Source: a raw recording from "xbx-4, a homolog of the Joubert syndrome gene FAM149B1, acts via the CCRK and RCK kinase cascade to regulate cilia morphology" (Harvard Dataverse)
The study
The authors film GFP-tagged XBX-4 in sensory cilia of live worms, wild type or dyf-18 mutant (DYF-18 is the worm's CCRK kinase), in AWA, amphid (head) and phasmid (tail) neurons. The collection was made for kymographs and particle velocity measurements. All recordings are deposited, including those filed as not moving or discarded, so movement should not be assumed.

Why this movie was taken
It is one of several dyf-18 mutant phasmid recordings. It shows a live tail; grey is XBX-4::GFP, with promoter (xbx-4) and tag order inferred from the file name. Dendrites and tissue autofluorescence may also appear; no structure is labelled. Single plane, one channel (488 nm), 512 x 512 px, 0.133 µm per pixel (about 68 µm across). 578 frames, 0.301 s apart, 0 to 173.5 s. No stimulus is recorded; age, immobilisation and orientation are unknown. Light smoothing, fixed contrast with gamma 0.5 (bright spots may clip), no bleach correction. Probably motion-aligned before deposit: shifting black borders and whole-image jumps or rotations can be artefacts.

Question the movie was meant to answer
Where is XBX-4::GFP in phasmid cilia lacking DYF-18, and does any of it move along them, and if so how fast?

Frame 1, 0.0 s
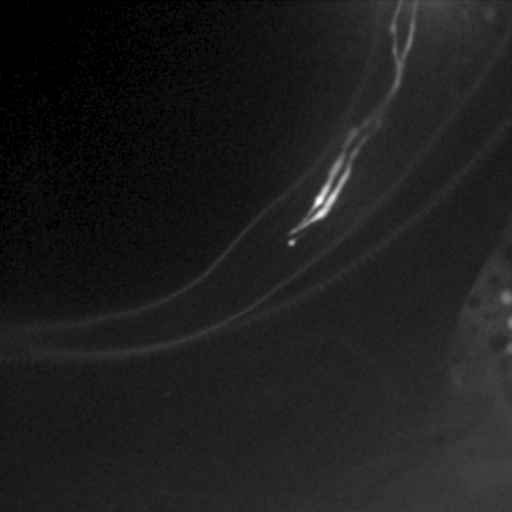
The phasmids are paired tail sense organs, and each normally houses two ciliated neurons, PHA and PHB. Their dendrites run back from cell bodies in the lumbar ganglion and end in cilia that reach toward a pore in the cuticle. In wild-type cilia, kinesin-2 motors carry IFT trains toward the tip and dynein-2 returns them. CCRK-family kinases such as DYF-18 help regulate ciliary length and transport in other work (PMC9391949), so this experiment asks whether XBX-4 still enters and moves when DYF-18 is missing.

Here, two XBX-4::GFP-labelled dendrites converge, run together, then separate into parallel processes pointing toward the tail tip. XBX-4 is unevenly distributed: moderate in the dendrites, weak where they separate, and strongest at a bend in each process, beyond which both processes taper sharply into thin ends. The separated stretch spans roughly 16 µm, about twice the 8 µm of wild-type PHA/PHB cilia (PMC11043347), so its proximal part is probably distal dendrite; with no transition-zone marker, the ciliary base cannot be placed. The enrichment could be protein stalled in the cilia or accumulated at their bases. A bright dot just beyond the tapered ends trails a faint streak back toward the processes, which mildly favours another ciliary tip over detached material. XBX-4 therefore reaches the sensory endings without DYF-18, but one frame cannot show whether it moves.

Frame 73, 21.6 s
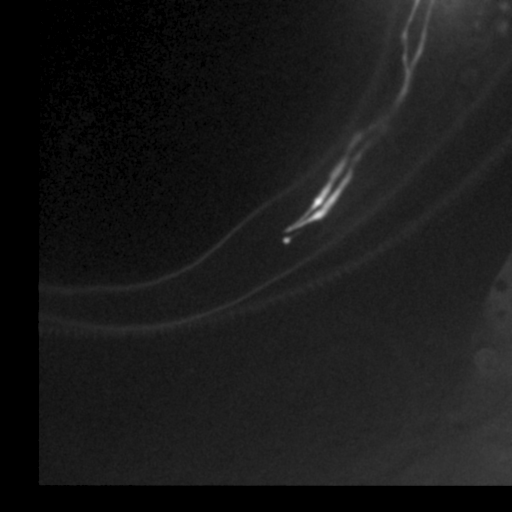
Most XBX-4 holds its position in these endings over about 20 s, while a little of it travels outward. The strongest accumulation in each process stays put relative to the other and to the point where the dendrites join. The separate bright dot also stays about 6.7 µm from the brightest patch, so it is probably anchored in or beside a ciliary ending rather than drifting freely. In the thin ends beyond the pools, however, faint patches shift tipward: between about 14 and 22 s one advances roughly 1 µm relative to its process, at 0.1–0.2 µm/s.

The worm moves too. After alignment is discounted, the labelled processes slide about 6 µm tailward, fastest in the first few seconds and then creeping. They rotate by about 5° as they go, probably because the animal slipped along its curved tail or bent slightly. Slightly weaker signal in parts of the processes could be bleaching or a focus change.

The stable pools show that much of the XBX-4 is retained without DYF-18, but the first outward patch suggests that some enters the thin ends and is carried along them, more slowly than the 0.5–1 µm/s usual for IFT in wild-type worm cilia.

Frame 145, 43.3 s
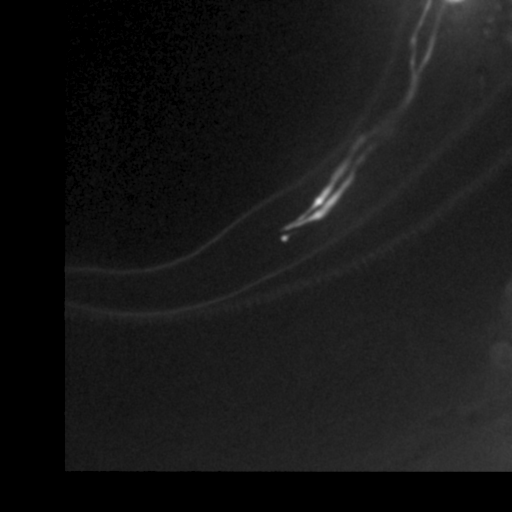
XBX-4 is moving out along the thin ends toward their tips while the pools behind it stay in place. An earlier patch reaches the outer part of the ends by about 28 s. From about 36 s a brighter one leaves the edge of a pool and advances from about 1.3 to 3 µm beyond it by 43 s, at roughly 0.2 µm/s, and a slower patch moves in the neighbouring process. The steady, one-way progress relative to the process points to motor-driven carriage, at a fraction of usual IFT speed, rather than diffusion or a focus change.

The worm is still creeping tailward along its own curve. With alignment discounted, the processes move nearly 4 µm and turn about 3°, with most of the slip in the second half. The cuticle stays almost on its original track, so sliding along a bent body now fits better than fresh bending at the tail. The patches advance relative to the neurons, so this slide does not account for them.

The brightest accumulation stays about 6.7 µm from the isolated dot, which turns with the processes, strengthening the case that it is anchored in the same tissue. The slip also brings a bright structure into view beside the dendrites, about 32 µm from the accumulations, probably a lumbar ganglion cell body, although autofluorescent tissue is possible.

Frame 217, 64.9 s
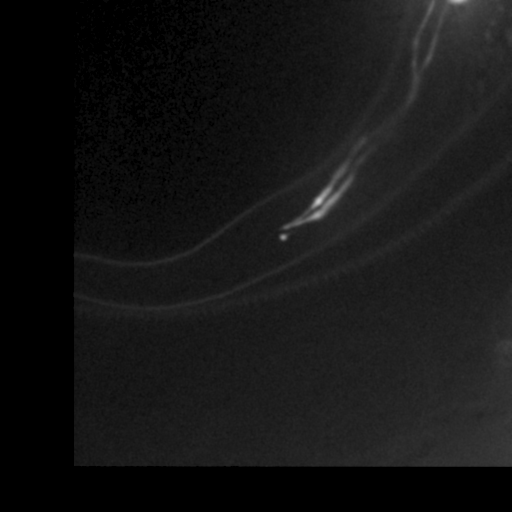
The travelling XBX-4 patch continues toward the ciliary tip, then fades from view as the worm's slide almost stops. It reaches about 4.5–5 µm beyond the main pool near 50 s, still at roughly 0.2–0.3 µm/s, close to where the two thin ends converge. Beyond that point, arrival at the tip, overlap with the neighbouring process and loss of contrast cannot be told apart. No clear new departure follows before 65 s, so outward traffic looks intermittent.

Within the neurons, the brightest accumulation remains about 6.7 µm from the isolated dot. The pools have now persisted for over a minute, so much of this XBX-4 is probably anchored or exchanging in place; only a small amount is seen leaving. With alignment discounted, the processes creep only about 1.4 µm tailward, against nearly 4 µm before, which again fits sliding along a fixed curve.

The accumulations and dendrites both look dimmer, with softer detail. Because they fade together and no neighbouring segment brightens to match, bleaching or a focus shift explains this better than export from the endings. Transport without DYF-18 therefore persists but is slow, and no movement back toward the base can be made out.

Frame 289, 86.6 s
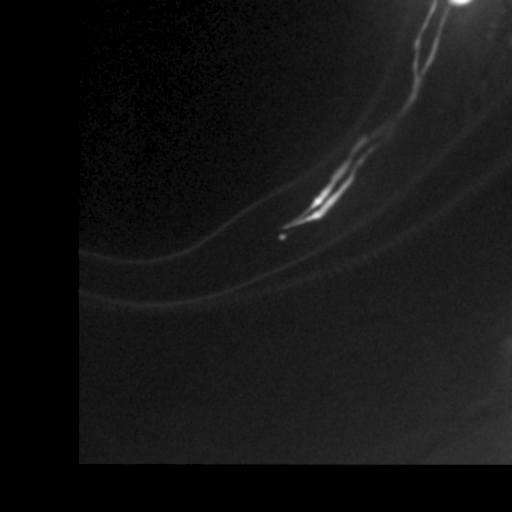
XBX-4 has not surged into the endings; the neurons have come back into focus. At about 80.5–81 s, within less than a second, the probable cell body, the dendrites and the pools brighten and sharpen together, with the pools roughly doubling. IFT-speed delivery at about 1 µm/s would need roughly 30 s to span these neurons, and would not sharpen separate segments at once. This recovery also shows that focus caused much of the earlier dimming, leaving less to bleaching.

The thin ends and the isolated dot do the opposite: they dim slightly as the pools sharpen. They probably lie together at another depth, with the endings tilting out of the plane beyond the bends. That brings the dot closer to the ciliary tips than to the pools in depth, which fits a tip from another ending. The dot remains about 6.7 µm from the main pool.

The sharper view shows strong XBX-4 pools at the bends of both processes, with thin, weakly labelled ends beyond. The worm creeps less than 1 µm, and the pools hold their places without DYF-18. The poor focus before 80 s and the jump itself leave any outward XBX-4 movement hard to follow in this interval.

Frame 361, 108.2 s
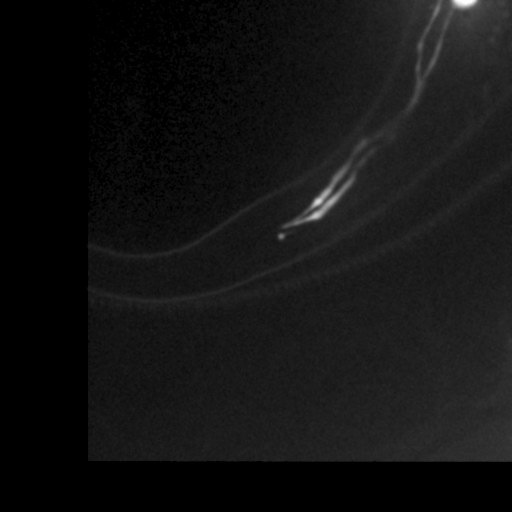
A fresh XBX-4 patch leaves the pool and travels out along a thin ciliary ending. Starting about 1 µm beyond the pool near 92–94 s, it advances tipward at about 0.2 µm/s and is roughly 4 µm out by 108 s. A slower patch, about 0.1 µm/s, moves out in the neighbouring process. With the second run in good focus, slow outward carriage without DYF-18 now looks like a recurring behaviour rather than a single event.

The worm keeps creeping tailward inside its bent posture. With alignment discounted, the endings move about 1.3 µm at 0.06 µm/s, and the dendrites near the probable cell body follow their own steeper course, which again fits sliding rather than a new bend. The whole neuron shares that creep, whereas the patches advance relative to it, so the two motions are distinct.

XBX-4 stays pooled at the bends of both processes, which dim somewhat, probably through bleaching and focus. The isolated dot fades less, and the faint streak from it toward the processes persists. This modestly favours the dot being the tip of a thin cilium rather than detached material. No movement back toward the base can be made out.

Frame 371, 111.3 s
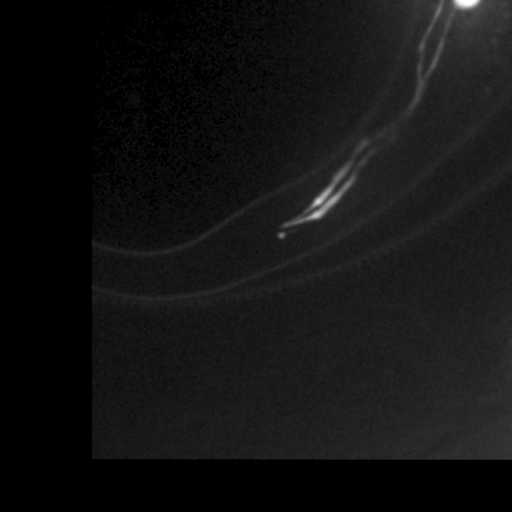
The worm slides tailward faster than before, while XBX-4 in its phasmid endings keeps its overall layout. With alignment discounted, the endings advance about 0.5 µm in 3 s, nearly 0.2 µm/s, against 0.06 µm/s on average over the previous interval. The dendrites near the probable cell body move a similar distance along their steeper course while the tail outline stays close to its track, which fits the same slide along a fixed curve.

The pools at both bends keep their shape, and the isolated dot stays about 6.7 µm from the main one. The faint streak beside the dot persists, mildly supporting a thin ciliary end.

The XBX-4 patch that left the pool earlier is now in the outer part of the thin ends and still edging tipward. At its speed of about 0.2 µm/s it would gain only some 0.5 µm in these 3 s, less than its own blurred length, so closely spaced views make it look almost still. No conspicuous patch crosses the thin ends at ordinary IFT speed, which would cover about 3 µm here. Dim particles, or ones hidden within the bright pools, could still be missed.

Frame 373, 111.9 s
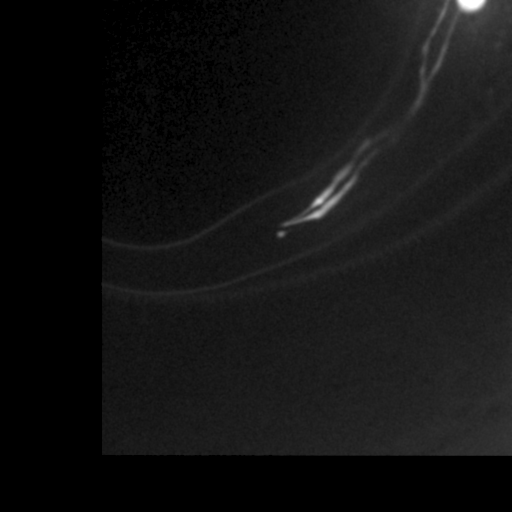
The worm makes a sudden slip backward, and its phasmid neurons ride along inside the tail. With alignment discounted, the endings travel about 1.4 µm tailward in 0.6 s, roughly 2 µm/s, or ten times the earlier rate, with slightly more of the shift in the second half. The dendrites and probable cell body move a similar distance along a steeper path, while the tail cuticle stays close to its track. This again fits sliding along a fixed curve, probably pushed by muscle contraction farther forward, though passive slip is possible.

The speed exceeds typical IFT, but the whole neuron shares it, so it is not transport. XBX-4 keeps its pools at both bends, with the dot still about 6.6 µm from the main one. The dot briefly stretches mid-slip, probably from motion blur, so such smearing is weak evidence for a ciliary shaft. No particle moves relative to its process, but this blurred 0.6 s is a poor test of transport without DYF-18.

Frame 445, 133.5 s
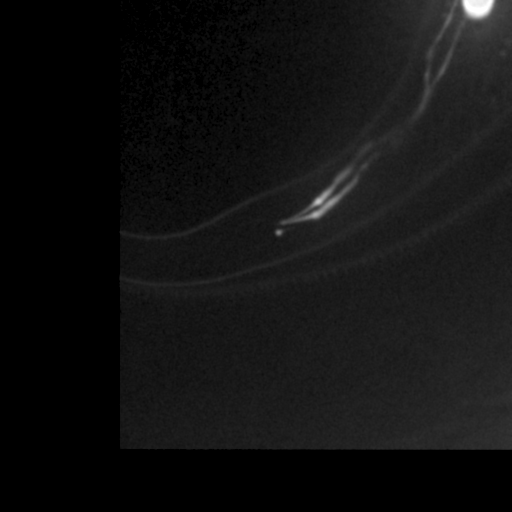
The worm is settling after its slip, and its phasmid endings ride along with most XBX-4 still in place. With alignment discounted, the endings slide about 2.5 µm tailward. More than half of this falls in the first 3.6 s (roughly 0.4 µm/s), then the slide slows to under 0.1 µm/s, suggesting that a brief push relaxed. The processes turn about 3°, the dot with them, while the probable cell body follows a steeper path, so the neurons are still following the curve of the body. As the bright rounded structure enters further, one dendrite can be seen running straight into it, which strengthens its reading as a lumbar ganglion cell body.

The isolated dot rounds up as the motion slows, supporting motion blur as the cause of its stretch. XBX-4 remains concentrated at both bends, about 6.7 µm from the dot. The more proximal processes look fainter and patchier, probably through a small focus change, since the pools do not visibly gain signal.

In the thin ends the outward traffic is weaker here, but not absent. The earlier patch reaches the outer ends within the first couple of seconds, and from about 128 s a new one moves tipward from a pool at roughly 0.2 µm/s. Most XBX-4 is therefore retained without DYF-18, with slow, intermittent release toward the tips.

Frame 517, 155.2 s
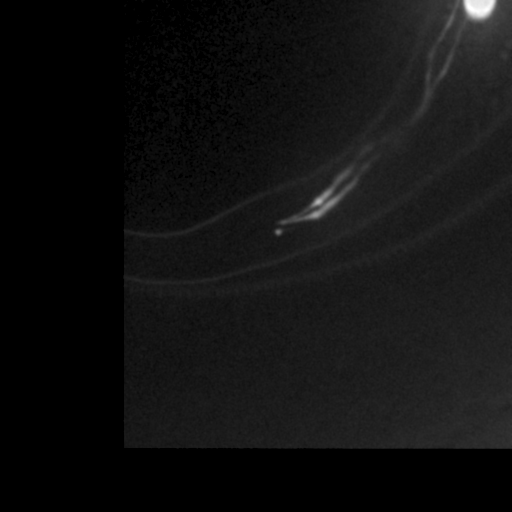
The worm has almost come to rest, and XBX-4 still moves outward through its phasmid cilia. With alignment discounted, the endings creep only about 0.5 µm tailward in nearly 22 s, a fairly even 0.025 µm/s, so the tissue is now nearly still. Against it, patches cross the thin ends tipward, most clearly between about 139 and 150 s, when signal advances from about 1.5 µm beyond the pools to the outer ends at 0.2–0.3 µm/s. That is roughly tenfold faster than the creep and directed along the processes, so sliding cannot explain it. The two ends converge too closely for every patch to be assigned to one of them.

XBX-4 stays pooled at both bends, with thin, weakly labelled ends beyond and the isolated dot still about 6.7 µm from the main pool. The dendrites and processes become slightly dimmer and softer, and a small focus change with some bleaching explains this better than export, because the dendrites fade along with the pools.

Pools that outlast both the slip and the quiet period suggest that XBX-4 is retained at particular sites in these DYF-18-lacking endings, while small amounts leave for the tips at well below ordinary IFT speed.

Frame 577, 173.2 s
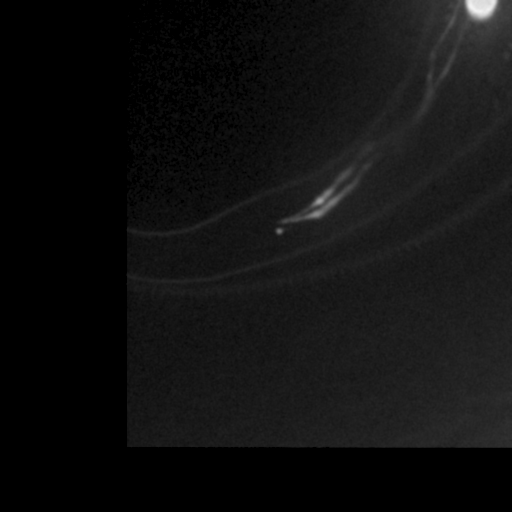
The worm has come essentially to rest, so its phasmid endings now give the steadiest view of XBX-4 without DYF-18. With alignment discounted, the neurons creep only about 0.3 µm tailward in 18 s, and the cuticle stays in place. XBX-4 remains pooled at both bends, with the main pool still about 21 µm from the dendrite junction and 6.7 µm from the isolated dot. Dimming of the labelled processes is probably bleaching or focus.

From about 162 s a patch in the thin ends advances a little over 1 µm tipward at roughly 0.1 µm/s, while the rest of the neuron is almost still. Outward movement therefore continues, at the slow end of the range seen in this animal.

The persistent step from strong label to thin ends, which reach about 5–6 µm beyond the main pool, has two plausible readings. The pools may mark ciliary bases, with little XBX-4 passing into the cilia at a time, or XBX-4 may fill the proximal cilium and thin out in distal segments. Outward runs that begin at the pools' edges, and thin ends not far short of the 8 µm of wild-type PHA/PHB cilia (PMC11043347), favour the first. A transition-zone marker would separate these.

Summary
Phasmid neurons build XBX-4 in their cell bodies and send it through dendrites to cilia near the tail surface. Wild-type cilia move cargo by IFT, which CCRK-family kinases help regulate in other work (PMC9391949). In this dyf-18 mutant, XBX-4 reaches the sensory endings and stays concentrated in two parallel processes, strongest at their bends, with thin, weakly labelled ends beyond. Faint patches leave the pools and travel along those ends toward the tips, slowly and intermittently.

The layout lasts from 0 to 173.2 s. The main pool stays about 21 µm from the dendrite junction and 6.7 µm from an isolated dot. Meanwhile, with alignment discounted, the neurons slide roughly 19 µm tailward along the body's curve and turn about 18°. They slide about 12 µm by 64.9 s, creep until 108.2 s, slip abruptly at about 111.3–111.9 s, then settle and are nearly still by 173.2 s. A sudden brightening of the pools, dendrites and cell body at about 80.5–81 s is a focus change, since the thin ends and dot dim at the same moment. Other shared dimming is focus and bleaching.

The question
The movie answers both parts, with limits. XBX-4 occurs in the cell body and dendrites and is enriched in the paired endings. Without a transition-zone marker, the pools could be ciliary bases or proximal cilia; the first is favoured.

Some of it moves. Relative to its process, XBX-4 travels tipward through the thin ends at roughly 0.1–0.3 µm/s, most clearly at about 36–50, 93–113, 139–150 and 162–173 s. This is separate from the worm's slide, which the whole neuron shares. Nothing conspicuous moves at the usual 0.5–1 µm/s, and no return movement is resolved, though dim particles could be missed. In three other dyf-18 recordings of this collection XBX-4 also moves tipward at about 0.2–0.4 µm/s, whereas in two wild-type recordings it moves at about 0.6–1 µm/s. Losing DYF-18 therefore probably slows XBX-4 rather than stopping it; the sample is small.

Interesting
First, the slow speed. DYF-18 loss could slow the IFT trains themselves, perhaps by changing which kinesin-2 carries them, or XBX-4 could ride a slower subset. The speed is measured, its cause a guess. Imaging XBX-4 together with an IFT protein and each kinesin in wild type and mutant would separate these.

Second, XBX-4 drops sharply beyond the bends, leaving thin ends 5–6 µm long. Similar pools with thin ends occur in the wild-type recordings, so the step is not created by losing DYF-18. It could mark restricted entry at the ciliary base or a proximal-to-distal boundary. Co-imaging a transition-zone marker would decide, and FRAP would show how fast the pools exchange.

Third, the isolated dot keeps its spacing and turns with the processes, so it is very probably anchored. A faint streak joins it from the start, and it shifts focus together with the thin ends, which favours a ciliary tip at their depth; a retained vesicle or debris is possible. A z-stack with a membrane marker could decide.

